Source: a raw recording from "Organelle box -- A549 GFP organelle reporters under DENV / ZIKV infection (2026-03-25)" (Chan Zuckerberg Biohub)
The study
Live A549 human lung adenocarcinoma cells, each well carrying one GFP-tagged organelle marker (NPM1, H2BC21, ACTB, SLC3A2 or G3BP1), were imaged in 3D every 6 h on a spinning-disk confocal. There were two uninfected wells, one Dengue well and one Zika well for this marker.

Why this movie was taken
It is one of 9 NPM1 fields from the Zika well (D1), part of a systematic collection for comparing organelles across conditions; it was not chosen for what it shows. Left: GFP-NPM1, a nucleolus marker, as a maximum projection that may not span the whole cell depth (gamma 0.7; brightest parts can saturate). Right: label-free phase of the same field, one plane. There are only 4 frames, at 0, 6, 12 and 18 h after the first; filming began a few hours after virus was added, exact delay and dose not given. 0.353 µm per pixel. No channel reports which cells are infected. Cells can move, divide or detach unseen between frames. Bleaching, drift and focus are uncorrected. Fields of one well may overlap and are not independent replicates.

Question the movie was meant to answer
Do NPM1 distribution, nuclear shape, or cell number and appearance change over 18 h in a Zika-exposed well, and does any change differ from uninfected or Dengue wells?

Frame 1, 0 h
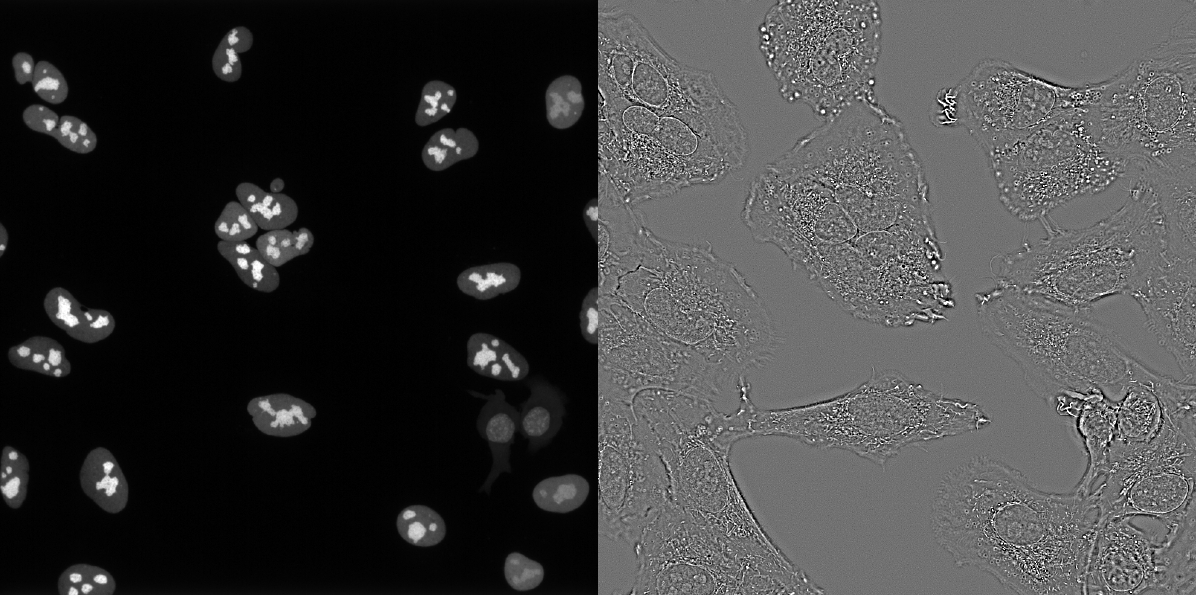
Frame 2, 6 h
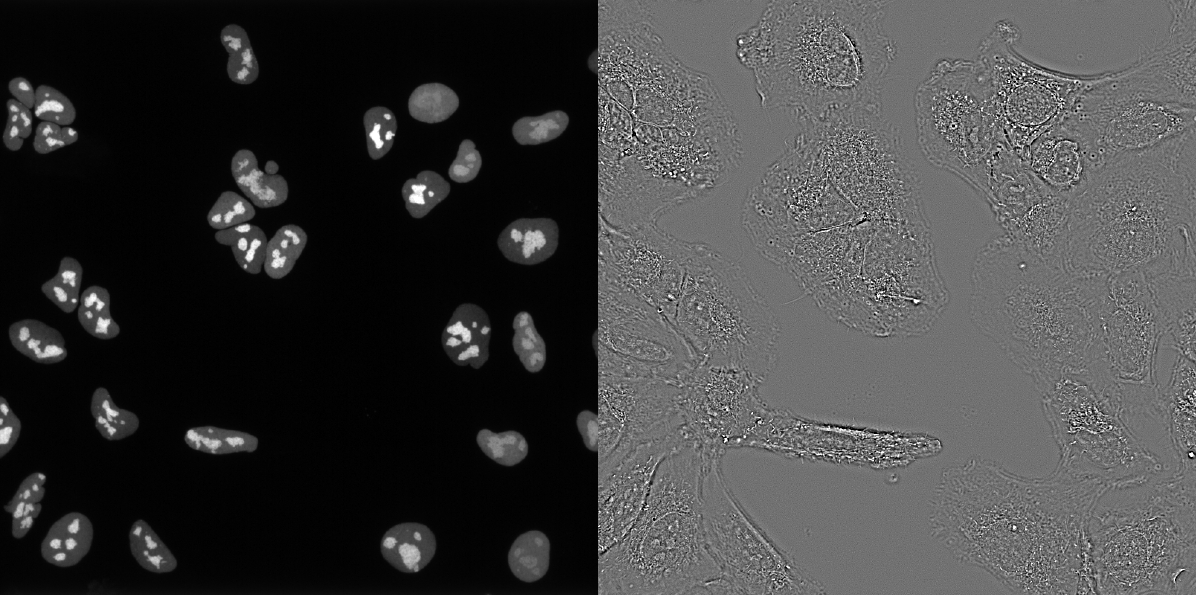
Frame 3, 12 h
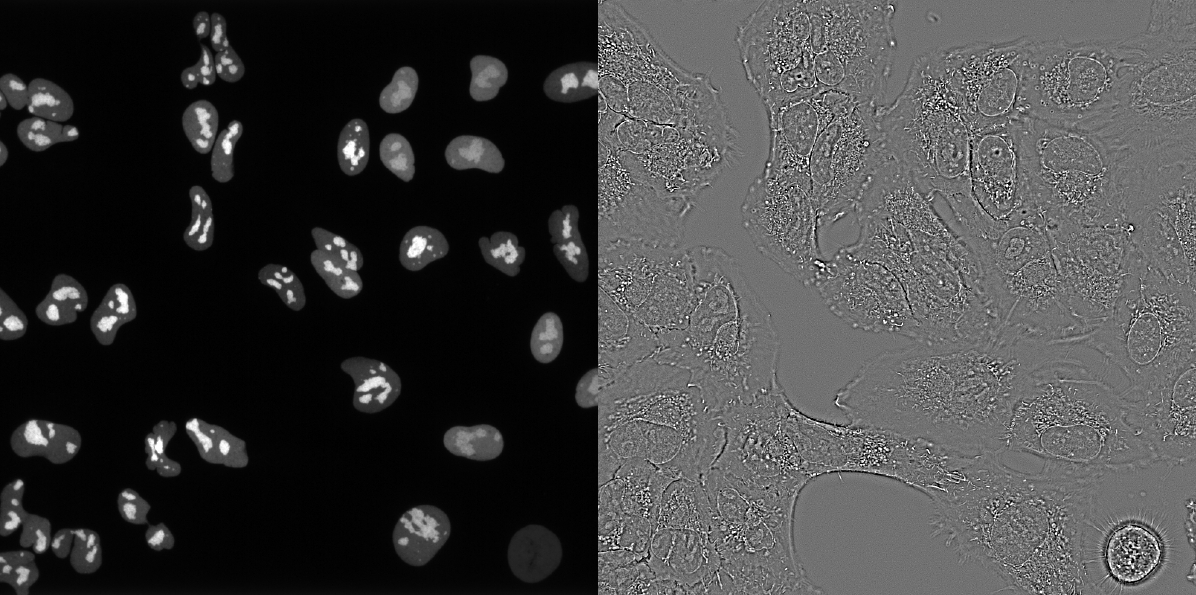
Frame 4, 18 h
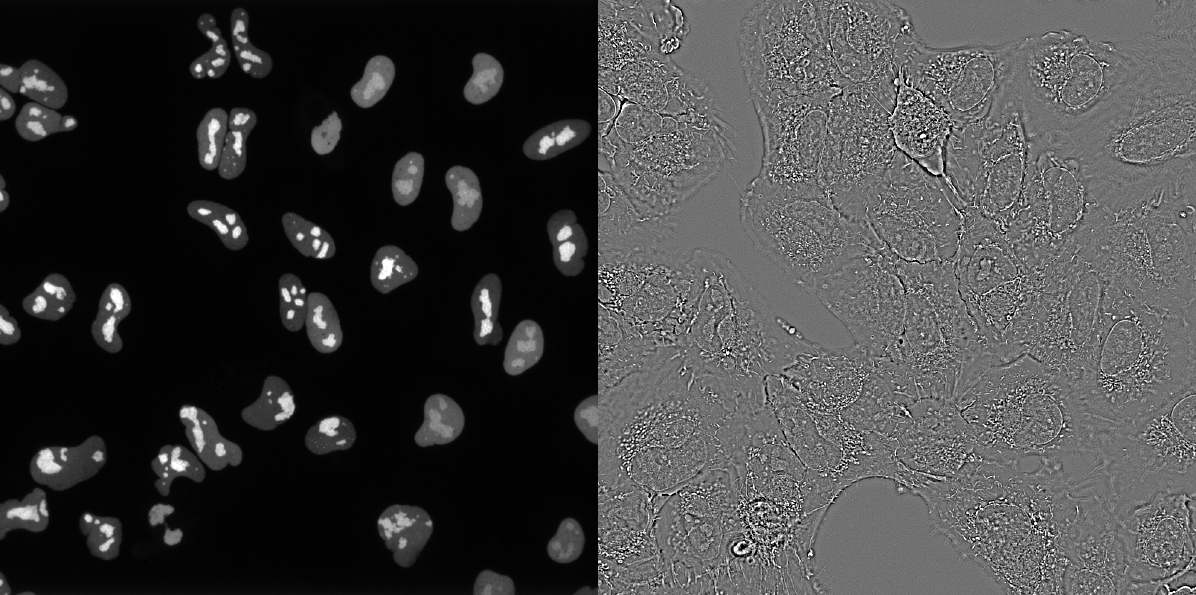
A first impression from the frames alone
Two shrunken nuclei lose nucleolar NPM1 but retain it inside the nucleus. At 18 h both nuclei are small and hold nearly even NPM1, with almost none in the cytoplasm; the likely precursors had bright nucleoli at 12 h. Nuclear retention argues against mitosis. The contracted nucleus also has small round holes that exclude NPM1, perhaps nucleolar remnants that lost their granular component or condensed chromatin. Two cells reaching a similar state in one 6 h interval suggests that nucleolar dissolution precedes nuclear envelope failure during death. Whether infection, DNA damage or ordinary death causes it cannot be told.

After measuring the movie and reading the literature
Two shrunken nuclei with evenly spread NPM1
In one field of a Zika-exposed well, 2 of 38 nuclei at 18 h (and 1 of 45 in a second field) were shrunken with the nucleolar protein NPM1 spread almost evenly but still mostly inside the nucleus, which looks like an early snapshot of cell death, though neither death, its order of events nor the virus's role was tested.

What cannot be tested comes first. No channel marks death, chromatin, a second nucleolar protein or infection, and frames are 6 h apart, so cause and order are not established. The one available test of a viral link found none: 3 of 115 nuclei at 18 h in the Zika well against 0 of 59 uninfected and 0 of 52 Dengue (both p = 0.55), all three from one well.

What is seen is clear. Two of about 38 nuclei in this field reach the same state at 18 h. Each shrinks (165 to 113 µm²; 165 to 81 µm² for the two-lobed one), loses its bright nucleoli, and roughly doubles its NPM1 level between them (35 to 68 and 75). The bright-to-dim ratio is 1.2-1.3 against a field median near 6. Both cells are contracted in phase. Neighbours keep sharp nucleoli, so focus or exposure is unlikely to be the cause. Maximum projection may, however, exaggerate the shrinkage and the fall in total signal, since rounding changes outline and thickness, and a nucleolus outside the projected depth would be missed.

One part of the first reading needs softening. NPM1 outside the nucleus is low but not absent: 1.2 in cell A's body and 2.0 in B's detached vesicle, against 0.65 around 40 other nuclei. Slight leakage, thicker cytoplasm or blur could explain this. The holes in A are real, two of them clear, but unidentified.

Early cell death is the best reading, about 75%. Mitotic cells here are dim throughout and early daughters look different. Reversible stress remains possible. A third cell, in ZIKV_2, matches. Condensed cells with dim or patchy GFP in ZIKV_5 and DENV_1 could be a later stage, but 0 of 3 cells were followed there, so nucleolar loss before major leakage is an inference (about 40%). I recognised no clearly dying uninfected cell for comparison; one contracted uninfected cell kept its nucleoli.

The record has no result or paper. The nearest work opened shows live EGFP-NPM1 dispersing under stress (PMC5133708). Zika lowers nucleolar NPM1 in neural progenitors (PMC5709411), and a review describes early cytosolic NPM1 in apoptotic fibroblasts (PMC7184752). What remains new is three unmarked examples of a known kind of response. Imaging at 5-10 min with chromatin, caspase and infection markers would settle it.

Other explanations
1. Mitosis: under 7%. Mitotic-looking cells are dim throughout (ZIKV_1 12 h: mean 14, area 269 µm²); these are small, bright, irregular. A brief prophase is not strictly excluded.
2. Early G1: under 5%. Early daughters show dim nuclei with small nucleoli and cytoplasmic haze; B's lobes already had bright nucleoli at 12 h.
3. Reversible nucleolar or osmotic stress: about 15%. NPM1 can disperse within 20-30 min of oxidative stress; no frame after 18 h exists. Loss of about half the projected nuclear area (2 of 3 cells) favours death.
4. Zika-driven nucleolar attack followed by death: about 8%, overlapping the main reading. For: nucleolar NPM1 falls in Zika-infected neural progenitors. Against: p = 0.55, infection unknown, nearly all neighbours keep nucleoli, and condensed dead-looking cells also occur in the Dengue field.
5. Image artefact: under 3% for the loss of bright nucleoli, since neighbours in the same frame keep them. A maximum projection would normally preserve a bright nucleolus, unless it lay outside the projected depth (possible in a rounded cell). Projection can exaggerate the area and total changes, because rounding alone shrinks the outline and thickens the nucleus. Six-hour sampling could make unrelated events look simultaneous.
6. Wrong 12 h precursor: about 15% for A, 5% for B; the 18 h state would stand.

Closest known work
Nearest: PMC5133708 (opened, keyword passages). Live EGFP-NPM1 disperses from nucleolus to nucleoplasm under many stresses, and it cites dispersal with apoptosis inducers. Same: marker and direction. Differs: acute chemical stress. Left as new: only three untreated-by-drug examples in contracted A549 cells, without a death marker.
PMC5709411 (opened, passages): Zika lowers nucleolar NPM1 in neural progenitors (11% without nucleolar NPM1 for one strain). Differs: fixed, infection-marked, neural, condensed nuclei excluded.
PMC7184752 (opened, passages): review of NPM1 reaching the cytosol early in apoptosis in mouse fibroblasts, before caspase-3 activation. Differs: here NPM1 is mostly nuclear in contracted cells.
PMC3819286 (opened, passages): NPM1 leaves nucleoli under heat. Differs: fixed, treated cells.
PMC7349056 (opened, passages): wild-type A549 largely resist Zika-induced death over days at low dose. Weak evidence against a viral cause, as dose here is unknown.
PMC11312075 (opened, passages): review of NPM1 in stress and apoptosis.

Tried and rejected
Threshold hits rejected by eye: nuclear buds, edge fragments, dim dividing cells. DENV_1 at 18 h (4,9; ratio 1.16) is a sliver of a nucleus cut by the frame edge, not a case; even if counted, Zika versus Dengue gives p = 1.0. Counting depends on the cut: ratio below 1.3 gives A and B only plus that sliver; below 1.4 adds the ZIKV_2 cell; below 1.55 adds ZIKV_1 6 h (432,103), ZIKV_5 (54,83) and ZIKV_2 (22,397), not counted because they are unshrunken, a different shape, or not clearly the same state. ZIKV_2 at 12 h (about 322,447) has diffuse NPM1 in a granular cell with an unshrunken 240 µm² nucleus; not counted, possibly dividing or intermediate. A small nucleus in a contracted uninfected cell (uninfected2_2, 18 h, 100 µm²) keeps nucleoli. A phase-texture search for dying cells was too noisy to use. The DENV test in a check had a wrong denominator and was rerun in a check. An unopened, unidentified folder (other8) was not used.

